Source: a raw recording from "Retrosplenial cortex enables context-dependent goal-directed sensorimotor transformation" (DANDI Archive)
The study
Thirsty head-fixed mice learn to lick for water within 1 s of a 3 ms whisker deflection, but only during one of two background noises, which alternate every 20 trials; licking after a 10 ms tone is always rewarded. The authors ask how context changes the flow of cortical activity from sensation to movement.

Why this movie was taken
It is one of many sessions, not selected for its content. Awake mouse RD040, left dorsal cortex through the cleared skull, widefield. GCaMP6f in layer 2/3 excitatory neurons (line inferred): brighter means more population calcium, but blood volume also alters brightness. One dF/F panel, each pixel's 25th percentile subtracted, black -1.3%, white +4.6%; no haemodynamic, motion or bleaching correction. Anterior right, lateral up, midline at the bottom; top right corner is outside the brain and can flicker. Recorded at 100 Hz, 15 raw frames averaged (0.15 s per frame), smoothed, 0 to 29.85 s. Pixels 27.8 µm; whether before or after 2x enlargement is unclear. Single cells are not resolved. Brown noise (whisker unrewarded); deflections at 2.9, 14.2 and 22.9 s, no lick response logged; other movements are unlisted.

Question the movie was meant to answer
Does cortical fluorescence change around whisker deflections in the unrewarded context, and if so where and when?

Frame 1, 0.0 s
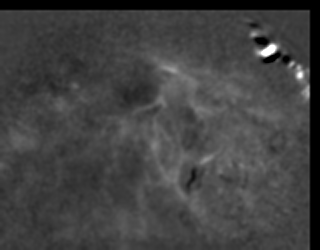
The dorsal cortex of this awake mouse is near its quiet baseline, almost 3 s before the first whisker deflection. GCaMP6f in layer 2/3 excitatory neurons reports their summed calcium, so each patch of tissue averages many cell bodies, dendrites and axons. Visual areas lie posteriorly, somatosensory cortex more centrally and laterally, and motor and frontal areas anteriorly.

In other mouse work, a brief deflection sends signals through brainstem and thalamus to the contralateral whisker barrel cortex. Activity then spreads to secondary somatosensory and whisker motor cortex, and into licking-related motor areas if the mouse responds. Here brown noise makes the whisker unrewarded, so the movie probes how far that sensory signal travels when no lick follows.

Fluorescence is now low and fairly even, with no area standing out as a strong focus. A slightly dimmer central-lateral patch could reflect lower local activity or more blood absorbing light; one frame cannot decide. Thin, branching lines, some bright and one sharply dark, follow the shapes of surface vessels and probably reflect changes in vessel calibre, blood content or slight brain movement rather than neuronal firing. Low calcium signal does not mean silence: sparse layer 2/3 spiking would be hard to see at this scale.

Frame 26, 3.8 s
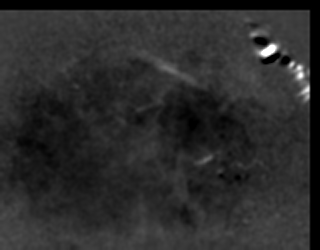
The cortex is already fluctuating strongly before the whisker moves. By 0.6 s, layer 2/3 neurons across anterior-lateral cortex, centred on tongue/jaw somatosensory cortex and reaching adjoining motor areas, raise their calcium together. This could accompany an unlisted mouth or face movement, or a spontaneous change in state. The rise has largely faded by 1.2 s, and by 1.5 to 1.8 s much of the same territory has fallen below its earlier level. Reduced firing may contribute, but the delay of about a second also suits local vessels delivering more blood, which absorbs light.

At 3.0 s, about 0.1 s after deflection, a compact patch in barrel cortex jumps by about 1.5%, with smaller rises toward secondary somatosensory cortex and in whisker motor cortex. So abrupt a step, at this time and place, fits a whisker response, though other small patches came and went earlier and one trial leaves chance open. Tongue/jaw somatosensory cortex follows, climbing about 2% by 3.3 s out of its dip, with a weaker rise in anterior motor cortex. No lick is logged, so this may be a small mouth movement, a sensory signal reaching mouth areas, or a repeat of the 0.6 s event. By 3.8 s all of it has faded, and posterior and anterior-central cortex are dim.

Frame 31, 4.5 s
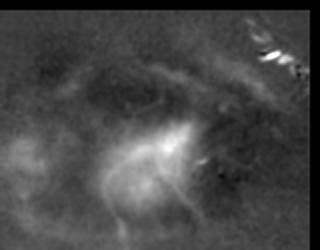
Layer 2/3 neurons in a large central-medial territory now raise their calcium together, starting at 3.9 s, about 1 s after the deflection. Its position suits limb and trunk somatosensory cortex, perhaps reaching adjoining motor cortex. Most of the territory is active by 4.2 s; by 4.5 s its anterior-lateral end, possibly forelimb cortex, has become the strongest focus. A direct whisker response would arrive within tens of milliseconds, so this delayed, more medial activation probably reflects an unlisted body or limb movement, with sensory feedback and motor signals combined, or a spontaneous event.

Vessel outlines turning from dark to bright between 3.9 and 4.1 s suggest a slight brain shift, which fits movement but also contaminates fine detail. A strip near the anterior-lateral edge brightens early and partly fades, so it could be orofacial activity or motion. Posterior, probably visual, cortex recovers from its dip and brightens by 4.5 s, while much of anterior cortex stays dim, showing that activation is selective.

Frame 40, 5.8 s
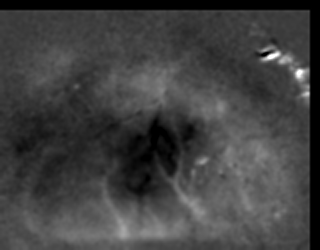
Layer 2/3 neurons of the central-medial territory, probably limb and trunk somatosensory cortex, have stopped their joint burst, and their blood supply now seems to dominate the signal. Fluorescence drops sharply by 4.8 s, fast enough for GCaMP6f calcium to clear after firing ends. It then falls below its surroundings from 5.0 s, first at the former anterior-lateral focus, and is darkest near 5.7 s. That timing, over a second after activation began, and the dark branching pattern suit local vessels dilating and bringing in more light-absorbing blood. Reduced firing could add to the dip. Bright branches crossing it may be veins, or residual brain shift.

Posterior, probably visual, cortex stays raised until about 5.1 s, then dims. Anterior, probably motor and frontal, cortex recovers from its dip and stays modestly raised from 5.4 s. Lateral cortex brightens abruptly at 5.8 s, possibly new activity, but nearly 3 s after deflection, too late for a direct whisker response.

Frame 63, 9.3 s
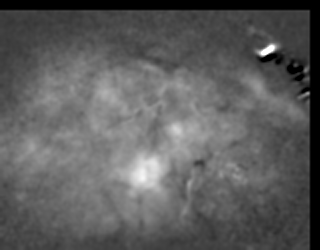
Layer 2/3 neurons of the central-medial territory, probably limb and trunk somatosensory cortex, fire together again without any whisker deflection. This supports the earlier reading that their 3.9 s burst reflected movement or spontaneous activity. Before that, the lateral brightening at 5.8 s spreads into a compact posterior-lateral focus, perhaps higher visual or auditory cortex, which peaks near 6.2 s. Barrel cortex then drops by nearly 2% within 0.3 s, quicker than blood inflow alone would suggest, while mouth and anterior cortex brighten again by 6.9 s.

The limb territory starts firing at 7.2 s and is bright at 7.5 s while lateral and anterior, probably motor, cortex is dark; by 8.1 s activity is strongest in patches extending anterior-laterally. Vessels turning from bright to dark suggest brain shift, so part of the darkening may be movement or blood rather than reduced firing.

The burst weakens by 8.4 s, and the anterior-lateral margin brightens at 8.6 s, possibly orofacial cortex or edge motion. By 9.3 s fluorescence is raised broadly, including posteriorly, with two compact foci, perhaps hindlimb and forelimb cortex. Movement with increased arousal could explain this, though falling blood volume could contribute to the diffuse rise.

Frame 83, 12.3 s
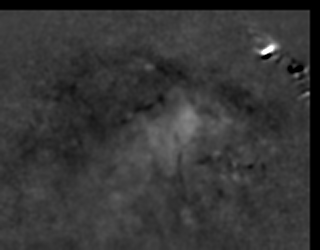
Layer 2/3 neurons across most of the dorsal cortex become active together, then quieten, all without a whisker deflection. The two compact foci, perhaps hindlimb and forelimb cortex, fade by 9.8 s as activity shifts to posterior, probably visual, and anterior-medial, probably motor, cortex. By 10.4 s an oval central-lateral patch also brightens; it may be barrel cortex driven by self-generated whisking. The former hindlimb focus is then relatively dim, as expected if calcium has cleared and local blood volume has risen, but it refills by 10.8 s, when nearly all areas are raised.

A brain-wide change in arousal, with or without movement, probably underlies this. Most of the signal collapses between 10.8 and 11.3 s, which fits falling GCaMP6f calcium better than slow blood changes alone. By 12.3 s only a modest central-anterior patch, possibly forelimb cortex, remains. Posterior-lateral cortex and vessels are dark, suggesting delayed blood inflow, so the cortex approaches the 14.2 s deflection from a still-recovering baseline.

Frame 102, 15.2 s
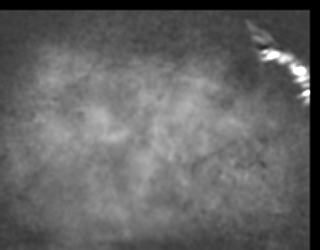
Layer 2/3 neurons in barrel cortex probably answer the second deflection, and activity then spreads until most of dorsal cortex rises about 1 s after it. Beforehand, barrel cortex fires without a stimulus, building up from 12.6 to 12.9 s, perhaps with self-generated whisking. At 13.2 s a compact central-medial focus, probably hindlimb cortex, and the anterior-lateral margin are bright while anterior, probably motor, cortex is dark. By 13.8 s both are fading and a posterior, probably visual, focus is active. An unlisted movement could explain this sequence, although motion may contribute at the margin.

At 14.3 s, about 0.1 s after deflection, a compact patch steps up at almost exactly the spot that responded at 3.0 s, and by 14.4 s it has gained nearly 2%. Whisker motor cortex has by then risen about 1%. These two steps are the sharpest local rises at that barrel cortex spot so far, quicker than its unstimulated build-up near 12.9 s, which makes a whisker response likely. The former hindlimb focus is now dark, as expected from delayed blood inflow.

Anterior cortex is broadly raised by 14.7 s and nearly everything by 15.2 s. Because a similar broad rise occurred at 10.8 s without deflection, arousal or movement is as likely as a whisker-triggered cause for this later part.

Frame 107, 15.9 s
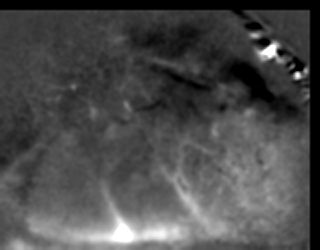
Layer 2/3 neurons in the central-medial band, probably hindlimb through forelimb cortex, fire in the strongest burst so far, most likely because the mouse makes a vigorous movement. The band brightens by 15.3 s, exceeds the display range at 15.5 s, then fades by 15.8 s, a fall fast enough to suggest calcium clearance more than slow blood inflow. It comes about 1.1 s after deflection, much like the 3.9 s burst, so a delayed reaction to the whisker is possible, but the burst near 8 s needed no stimulus.

The brain probably shifts too: paired bright and dark vessel edges appear by 15.3 s, so the size of the burst is uncertain. The midline strip, probably the sagittal sinus, and veins joining it stay bright as cortex dims. A calcium-insensitive GFP mouse in this dataset shows the same bright sinus, bright veins and dark lateral edge at the time of licking, so they reflect displacement or blood rather than firing. By 15.9 s posterior and lateral cortex is dark, while anterior-medial, probably motor, cortex stays modestly raised. Tissue near the midline also rises in the GFP mouse, so this need not be continuing motor activity.

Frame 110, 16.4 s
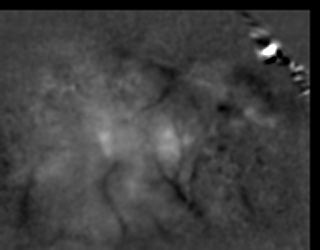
The mouse probably ends its vigorous movement or settles into a new posture, letting the brain shift back as layer 2/3 activity moves to other areas. The sagittal sinus and its joining veins stay bright through 16.1 s and weaken at 16.2 s. By 16.4 s the midline strip has lost its brightness and the veins are dark, together with a sudden easing of the lateral dark bands. So abrupt and widespread a reversal suits displacement, or a rapid pressure change in the veins, better than gradual refilling.

Anterior-medial, probably motor, cortex dims in the same step, as expected if its raised signal was largely part of the displacement.

Posterior and posterior-lateral cortex starts brightening at 16.2 s, before the main vessel reversal, which favours real calcium activity there. Two central foci, perhaps trunk and forelimb cortex, stand out at 16.4 s, probably with sensory feedback from posture, although the shift blurs their size. About 2.2 s after deflection, this is too late for a direct whisker response.

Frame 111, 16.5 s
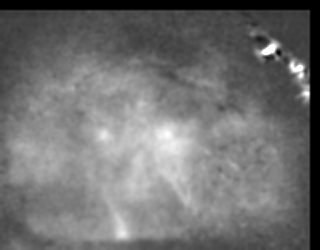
Layer 2/3 neurons across most of the dorsal cortex probably become active together, within about 0.15 s. GCaMP6f can rise this quickly, whereas activity-driven blood flow usually takes longer. The two central foci, perhaps trunk and forelimb cortex, persist, and the more anterior one strengthens and spreads. Posterior, probably visual, and anterior, probably motor, cortex rise in the same step. The area beyond the lateral edge of the cortex changes little, which argues against a change in illumination.

The sagittal sinus and several veins flip from dark to bright again, so the brain partly returns to its displaced position of 15.9 s, or blood again leaves these vessels. This adds to the rise but probably explains only a small part of it: cortex away from the vessels gains more than 1%, and the lateral dark bands do not come back. The idea that the mouse had stopped moving now looks doubtful; renewed movement with arousal fits better. At 2.3 s after deflection, this is too late for a direct whisker response and resembles the unstimulated rise at 10.8 s.

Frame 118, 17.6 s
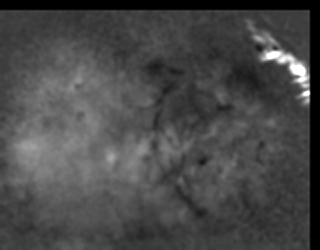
Layer 2/3 neurons narrow the brain-wide rise into two strong regional bursts, then quieten. A central band, probably forelimb cortex with adjoining trunk cortex behind it, stays strongest from 16.8 s just as the bright veins fade, so vein brightening cannot explain it and calcium is the likelier source. Hindlimb cortex, which had risen with the rest, is already declining. Posterior, probably visual, cortex builds from 16.6 s and peaks around 17.1 to 17.2 s, slightly after the band. Renewed movement could drive both: limb feedback and motor signals in the band, and arousal or changed visual input posteriorly, though no behaviour is shown.

The band is still bright at 17.2 s, then loses more than half its signal by 17.4 s, fast enough for calcium clearance; the posterior focus declines more slowly. By 17.6 s dark branches cross central and anterior cortex, about 0.8 s after the band stood out, suggesting that dilating vessels bring in absorbing blood. One branch lies close to a formerly bright vein, so brain shift may contribute. Posterior cortex and a compact central-medial spot stay modestly raised, so the quietening is uneven.

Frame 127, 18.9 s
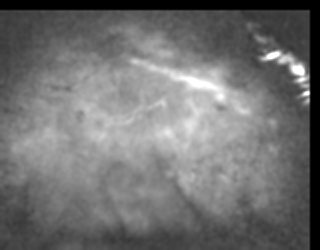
Blood flow is probably catching up with the burst that stood out at 16.8 s. The dark branches in central cortex sharpen by 17.7 s, and by 17.9 to 18.0 s the tissue around them falls below the display floor. Vessels darkening before tissue, about 1.2 s after the band stood out and over much of the same limb territory, suits dilating arterioles followed by a filling capillary bed. This strengthens the earlier hyperaemia reading, though reduced firing or brain shift may deepen so abrupt a drop.

Anterior-medial, probably motor, cortex brightens by 18.3 to 18.6 s while the dark patch shrinks. At 18.8 s tongue/jaw somatosensory cortex becomes the strongest focus, and by 18.9 s layer 2/3 neurons across most of the dorsal cortex appear active together. Blood volume usually recovers more slowly, so new calcium probably helps to fill the dip. A lateral vessel turns bright at 18.8 s and brilliant at 18.9 s, suggesting renewed movement and brain shift. Coming 4.7 s after deflection, this rise more likely reflects movement or arousal than the whisker.

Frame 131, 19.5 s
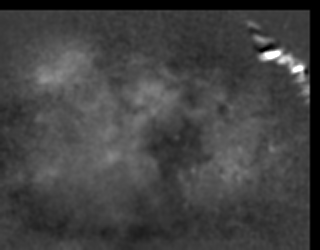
Layer 2/3 neurons end the brain-wide activation within about half a second, and the areas fall out of step as they quieten. The rise holds through 19.1 s, strongest in posterior, probably visual, cortex, even as the brilliant lateral vessel fades; displacement of that vessel therefore does not explain the broad signal. Fluorescence then drops almost everywhere by 19.2 s, fast enough for GCaMP6f calcium to clear as joint firing stops. The posterior focus outlasts the rest, then weakens by 19.5 s.

A dark patch opens in central, possibly forelimb, cortex at 19.4 s and deepens by 19.5 s. It lies in the region that dipped near 18.0 s, so leftover extra blood, briefly masked by new calcium, may be showing again; fresh inflow or reduced firing could add to it. A posterior-lateral area stands out only at 19.5 s, perhaps higher visual or auditory cortex, while a weaker patch between barrel and tongue/jaw somatosensory cortex persists from 19.4 s. Neither follows a whisker deflection closely, so spontaneous activity or self-generated movement is more likely.

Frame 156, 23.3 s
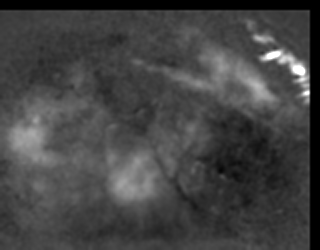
Layer 2/3 neurons pass through another brain-wide activation, settle, and then activate posterior and limb cortex just as the third deflection arrives at 22.9 s. The central dip is deepest at 19.8 to 20.0 s, with dark branches, which favours fresh blood inflow, and eases as the posterior-lateral focus, perhaps higher visual or auditory cortex, peaks near 20.4 s. Nearly all areas rise by 20.7 s, probably through arousal or movement. Activity persists longest in anterior, probably motor, and tongue/jaw cortex, recovers weakly near 22.2 s and has mostly gone by 22.8 s.

Vessels darken and the brain appears to shift in the same 0.15 s as the deflection, so a movement may have begun just before it or been triggered by it. By 23.0 s posterior, probably visual, cortex gains about 3% and the limb band 1 to 2%. Barrel cortex gains about 1% at the same time, and by 23.1 s a weak local peak lies on the spot that answered earlier deflections; a whisker response may be hidden in the larger event. At 23.3 s posterior cortex, a compact probable hindlimb focus and the anterior-lateral margin are bright, while anterior cortex is dark. Much of this pattern appeared at 13.2 to 13.5 s without a stimulus, so self-initiated movement is as likely as a startle-like reaction. Anterior darkening may combine reduced firing, delayed blood inflow and brain shift.

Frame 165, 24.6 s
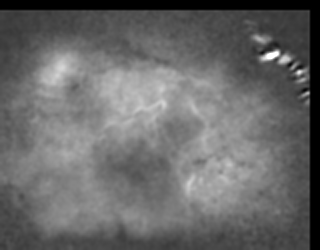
Layer 2/3 activity moves from one limb area to another, then gives way to a brain-wide rise. As the posterior, central-medial and anterior-lateral foci weaken, a compact central-anterior patch, probably forelimb cortex, brightens by 23.7 s and fades by 24.0 s. This hindlimb-to-forelimb order suits a posture change or step, though no behaviour is shown.

Branching vessels between the two areas darken most at 23.4 to 23.7 s. By 24.0 s the former hindlimb focus is dark too, suggesting that delayed blood inflow outlasts the calcium signal, though reduced firing may contribute.

From 24.3 s nearly all areas brighten, joined by a strong posterior-lateral focus, perhaps higher visual or auditory cortex. The former hindlimb focus and tissue overlapping the forelimb focus lag behind, consistent with extra blood masking new calcium there. Bright vessel lines suggest some brain shift. Starting about 1.4 s after deflection, the rise could be a delayed arousal reaction, but similar ones occurred at 10.8 and 20.7 s without a closely preceding stimulus.

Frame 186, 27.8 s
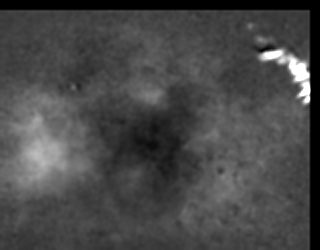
Layer 2/3 neurons complete one brain-wide rise, quieten, and then fire together again within two seconds. At 25.2 s the central limb band and tongue/jaw cortex are among the brightest; parts of the band lagged at 24.6 s, so they may simply have started firing later, rather than been masked by blood as I suggested. Vigorous movement could explain the burst; at 2.3 s after deflection, it is too late for a direct whisker response. The overall signal halves by 25.6 s, suggesting calcium clearance, while posterior cortex stays raised. A central-medial dip at 26.1 to 26.6 s fits delayed blood inflow.

Barrel cortex leads the second activation, jumping by about 1.7% at 26.7 s without a deflection, perhaps through self-generated whisking. By 26.9 s most areas have joined, with forelimb cortex strongest near 27.0 s. A lateral vessel and the anterior-lateral margin flash bright at 26.9 s, which suggests movement with brain shift. The activity fades by 27.5 s, lasting longest in posterior, probably visual, cortex. A more lateral and anterior dip then opens over the former forelimb focus and deepens by 27.8 s, about 0.8 s after its peak, as expected from fresh blood inflow, though reduced firing may add to it. A small patch between barrel and tongue/jaw cortex stands out beside the dip.

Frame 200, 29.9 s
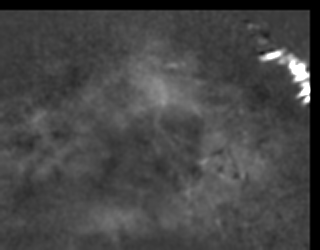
Layer 2/3 neurons pass through one more brain-wide activation, then quieten, without a whisker deflection. As the posterior, probably visual, focus stands out near 28.1 s, anterior-medial, probably motor, cortex joins in. By 28.5 s active cortex surrounds the central limb territory, which stays dark, as if extra blood there were masking calcium or its neurons were less active. That dip has largely filled by 28.7 to 28.8 s; a compact central-anterior focus, probably forelimb cortex, is strongest at 28.7 s, together with neighbouring tongue/jaw cortex. Movement with arousal could explain this order.

Posterior activity fades first; the forelimb focus and surrounding motor cortex remain raised at 29.1 s, then drop by 29.6 s. Dark tissue beside and overlapping the former focus suits delayed blood inflow, although shifting vessel lines implicate brain motion too. At 29.9 s only modest patches remain, one between barrel and tongue/jaw somatosensory cortex and one posterior-medial.

Across this movie, barrel cortex steps up within about 0.1 s of the deflections at 2.9 and 14.2 s, and ambiguously after the third. These responses are small beside recurrent activity unrelated to deflections, so averaging many trials is needed to measure their size and spread.

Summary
Layer 2/3 excitatory neurons across the dorsal cortex fire in regional and brain-wide episodes, followed by local blood-flow changes that also alter the signal. In this session the cortex rarely rests. The limb territory, probably hindlimb through forelimb cortex, bursts near 3.9-4.5, 7.2-8.1, 15.3-15.5, 16.5-17.2, 25.2 and 27.0 s. Compact foci, perhaps hindlimb and forelimb cortex, stand out at 9.3 s. Nearly all areas rise together around 10.8, 15.2, 16.5, 18.9, 20.7, 24.3-25.2 and 26.9 s, and much of the cortex again near 28.7 s. Posterior, probably visual, cortex often outlasts limb cortex, as at 17.2 and 19.2 s. Unlisted movement and arousal probably drive much of this, though no behaviour is shown. Bursts end within a few hundred milliseconds, as expected for GFP-based GCaMP6f. Dark, branching dips often follow about a second later, as near 5.7 and 18.0 s, probably through blood inflow, with brain shift or reduced firing contributing.

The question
Yes, but one clip settles only part of it. Barrel cortex steps up about 0.1 s after the deflections at 2.9 and 14.2 s, by about 1.5 and 2%, at the same spot. These are the two sharpest local rises there in the whole movie, so a whisker response is likely. Small rises accompany them in whisker motor cortex. After the first deflection tongue/jaw somatosensory cortex also rises, by 3.3 s, without a logged lick. After the third, barrel cortex rises about 1% by 23.0 s, but posterior and limb cortex rise more at the same moment, with signs of brain shift, so the cause is unclear. Larger activity begins about 1-1.4 s after each deflection (3.9, 15.2-15.5 and 24.3 s), reaching limb or nearly all cortex, yet equally broad rises at 10.8, 20.7 and 26.9 s had no closely preceding stimulus. Without rewarded trials, the effect of context cannot be judged.

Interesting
1. The whisker signal seems to reach barrel and perhaps whisker motor cortex even when the mouse does not lick, and barrel cortex also fires without a stimulus at 12.6-12.9 and 26.7 s, perhaps with self-generated whisking. Confidence is moderate for the first two barrel responses and low for spread. Average many whisker and no-stimulus trials, with whisker and body video.

2. Limb cortex darkens about a second after its bursts, most clearly at 18.0 s, when branches darken before tissue. This could be dilating arterioles followed by capillary filling. A calcium-insensitive GFP mouse in this dataset shows similar dark branching dips, and a bright sinus like that at 15.3-16.2 s, so neither needs calcium; GFP signals of comparable size to sensor signals are reported elsewhere (PMC12119086). Confidence is fairly high for blood and low for the vessel order. Interleave 405 nm excitation or green reflectance, with motion registration.

3. Activity moves from probable hindlimb to forelimb cortex at 23.3-23.7 s, and from limb to posterior cortex at 13.2-13.8 s. These could be a step or posture change and arousal or visual feedback. Confidence is moderate for the order and low for the cause. Track limbs, map areas by stimulation, and repeat in darkness.

